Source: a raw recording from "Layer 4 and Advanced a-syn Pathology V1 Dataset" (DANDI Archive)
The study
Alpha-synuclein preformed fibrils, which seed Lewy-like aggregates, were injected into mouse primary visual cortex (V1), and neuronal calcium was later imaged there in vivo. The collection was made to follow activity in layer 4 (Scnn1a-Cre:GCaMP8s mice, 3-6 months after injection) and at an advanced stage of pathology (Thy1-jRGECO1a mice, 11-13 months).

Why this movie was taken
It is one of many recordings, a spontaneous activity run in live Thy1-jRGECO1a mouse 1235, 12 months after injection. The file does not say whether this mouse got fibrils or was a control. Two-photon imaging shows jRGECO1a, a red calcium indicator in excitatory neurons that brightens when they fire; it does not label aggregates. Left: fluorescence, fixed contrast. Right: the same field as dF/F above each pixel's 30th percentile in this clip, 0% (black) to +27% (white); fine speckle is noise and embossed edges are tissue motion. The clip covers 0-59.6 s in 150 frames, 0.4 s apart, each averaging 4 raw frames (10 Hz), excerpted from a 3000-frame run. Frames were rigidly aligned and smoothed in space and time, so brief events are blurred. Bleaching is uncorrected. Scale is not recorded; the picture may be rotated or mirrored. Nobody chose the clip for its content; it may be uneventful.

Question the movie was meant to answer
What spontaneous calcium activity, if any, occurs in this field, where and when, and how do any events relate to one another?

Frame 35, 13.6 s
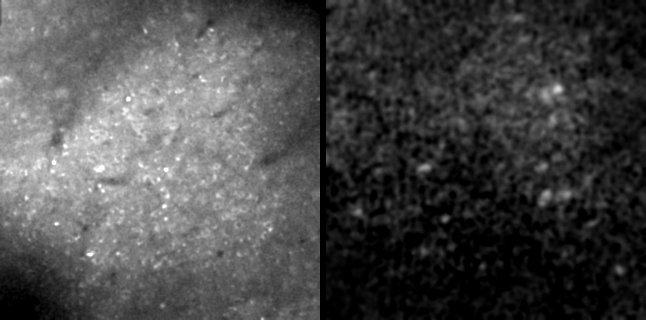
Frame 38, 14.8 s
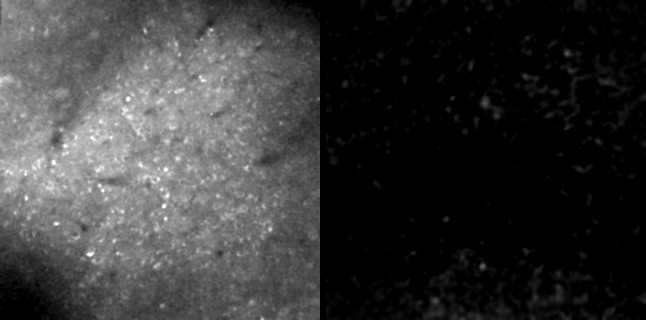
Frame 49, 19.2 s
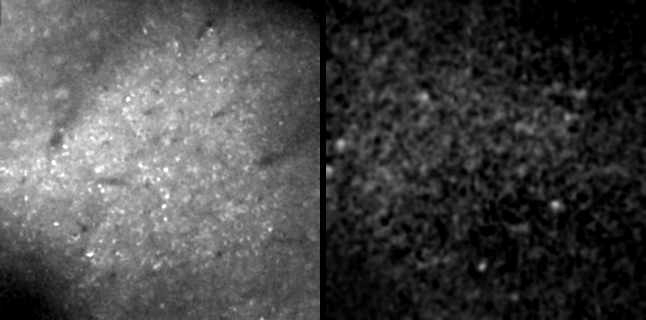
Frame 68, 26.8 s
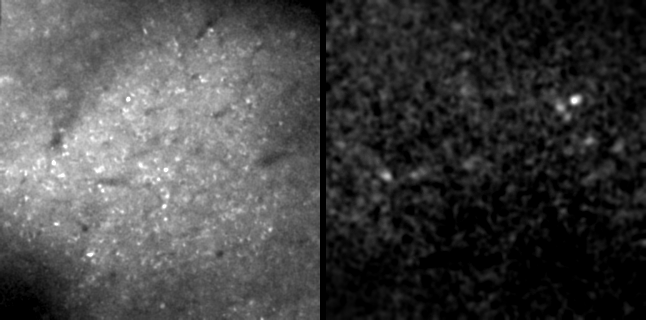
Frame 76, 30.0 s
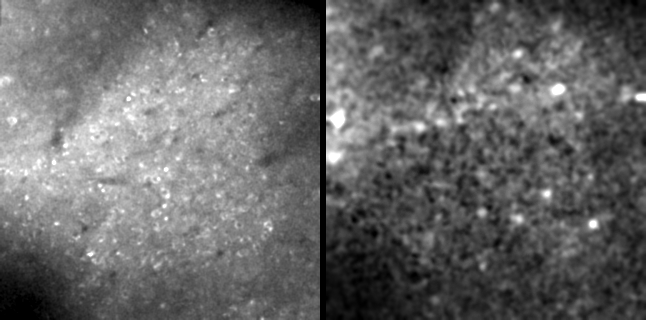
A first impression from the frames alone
Field-wide dim episodes recur every several seconds and may be partly vascular rather than neural. Seen: the field is nearly all at or below baseline near 12.4, 14.8-15.2, 25.6, 35.6, 44, 49.6 and 56 s, with fine texture unchanged. Many gaps are about 6-11 s. The notes favour neuropil calcium lulls and do not consider blood. Established: cortical arterioles show vasomotion near 0.1 Hz, and haemoglobin and overlying vessels can dim two-photon signals without moving the focal plane. Inference: vascular dimming would also preserve texture and speck contrast, so those controls do not separate it from a calcium lull. Sites that stay lit during the lows, as at 35.6 s, would then be true firing seen through a dimmer optical path.

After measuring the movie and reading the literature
Field-wide dimming looks like neural quiet, not blood
The visual cortex picture dims by about 3-6% every few seconds, but as a group its steady bright specks keep their brightness and its dark vessel-like patches do not widen, so the dips look more like shared pauses in brain-cell activity than like blood blocking the light.

What could not be tested comes first: there is no electrophysiology, behaviour record, static fluorophore, haemoglobin signal or identified control mouse, so the cause is inferred.

The dim episodes are real. With the display inverted to raw units, the field falls 3-6% below its median at about 12.4, 15.2, 26, 31.6, 35.6, 44, 49.2 and 56.4 s. Averaging and smoothing could not create these falls, and the left panel has no baseline; the blackout look on the right comes from its black level. The rhythm is loose: gaps of 2.8-10.8 s, no spectral peak above a red-noise null (p=0.55).

Absorption by blood, like a laser change, must scale steady bright specks by the same fraction as everything else. A neuropil calcium fall should spare them. Pooled specks had slope -0.09 +/- 0.13 per unit field change; dimming predicts 1, and injected dimming was recovered at 1.00-1.15. Singly, 39 of 49 specks lay below half. In 6 of 8 lulls the specks fell less than half as much as the field. Against this, 10 of 49 specks did not, and at 12.4 and 56.4 s the pooled specks fell as much as the field or more. An additive light offset is unlikely, since dark spots became shallower in proportion (0.97 +/- 0.10, 60 spots). Twelve dark, vessel-like patches did not widen (p=0.74), though an added 2% dilation was detected.

Active sites averaged 2.9 per frame in the lows and 9.0 in the highs (r=0.55; 0.33 without the brightest frames). They were fewer than in flanking frames in 6 of 8 lulls and more in 2. Negative-going sites also rose in bright frames (r=0.23), so part of this link is noise or motion.

Fluctuation recurs in all five other movies. Pure dimming is clearly rejected in three, weakly in one, and not in rec_16238688, the same mouse a month earlier (slope 0.83 +/- 0.26).

So blood as the main cause is not supported in this clip. Shared lulls of excitatory activity fit best (83%), with a vascular share up to about a fifth of the swing allowed. GFP controls in V1 show haemodynamic signals near 1% (PMC12119086). That the specks are lysosomal indicator is an inference from PMC6181368.

The nearest known result is coherent, state-dependent neuropil fluctuation in V1 (PMC5519560); neuropil signals also correlate with LFP slow oscillations (PMC9950142). Only this control is new. No source paper was found; the record is silent. No link to synuclein can be drawn. Stronger row-wise than column-wise residual variance in this clip is unexplained.

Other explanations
1) Haemoglobin or overlying-vessel dimming as main cause (the finding): about 6% in this clip. For: 2 of 8 lulls and 10 of 49 specks do follow the field; rec_16238688 allows it. Against: pooled slope 8.5 SD below 1, no dark-patch widening with 2% sensitivity, no significant 0.1 Hz peak. A minor share is not excluded.
2) Laser power or multiplicative gain: about 1%. Also predicts slope 1.
3) Additive offset or ambient light: about 4%. Predicts a dark-spot slope of 0; measured 0.97. For a scan-locked part: row-wise variance 3.08 against column-wise 0.56 (e-4), unexplained.
4) Axial motion: about 6%. Mean-texture correlation is slightly better in the lows (r=-0.43), opposite to defocus; small motion not ruled out.
5) Processing: 4-frame averaging and 1-2-1 smoothing blur dips and cannot create field-mean falls of 4-6%; they make the gaps look more regular. The 30th-percentile baseline and zero clipping make small dips look like blackouts on the right, but the left panel, which has no baseline, shows them. The 60 s excerpt limits any 0.1 Hz test.

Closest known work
Nearest: PMC5519560 (opened), mouse V1 L2/3. Same: stimulus-independent neuropil modulations coherent over at least 200 um, stronger than between cells, and brain-state dependent. Differs: OGB/GCaMP6s, gratings, no synuclein, no speck test. Left as new: only the speck and dark-spot check in this dataset; no new biology.
PMC9950142 (opened): Thy1-GCaMP6f L2/3; field and neuropil signals correlate with LFP, including slow up and down states. Differs: somatosensory, anaesthetised.
PMC12119086 (opened): two-photon GFP controls in V1; haemodynamic changes about 1% dF/F at locomotion onset. Same: the rival mechanism. Differs: green fluorophore, event-triggered.
PMC6181368 (opened): Thy1-jRGECO1a; indicator accumulates in lysosomes, a plausible speck identity.
PMC8643497 (opened): PFF mice, raised spontaneous activity and synchrony in S1; differs in region and indicator, neuropil corrected out.
PMC12361817 (abstract only): vasomotion band 0.05-0.25 Hz in awake mice.

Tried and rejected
Periodicity near 0.1 Hz: not significant. Dark-patch area or depth tracking brightness: null, with a passing control for area in the main clip. Travelling wave: best lag 0 top-bottom and left-right. Pixel slope against mean (0.54 local, 1.2 large scale; 1 = multiplicative): the large-scale value would fit dimming as well as neuropil, and the local value mixes cells and dark spots, so it does not decide. Whole-texture gain slope 0.40 is intermediate for the same reason. Single-lull speck readings (-5.1% to +3.5%) are noisy. One script failed on syntax.

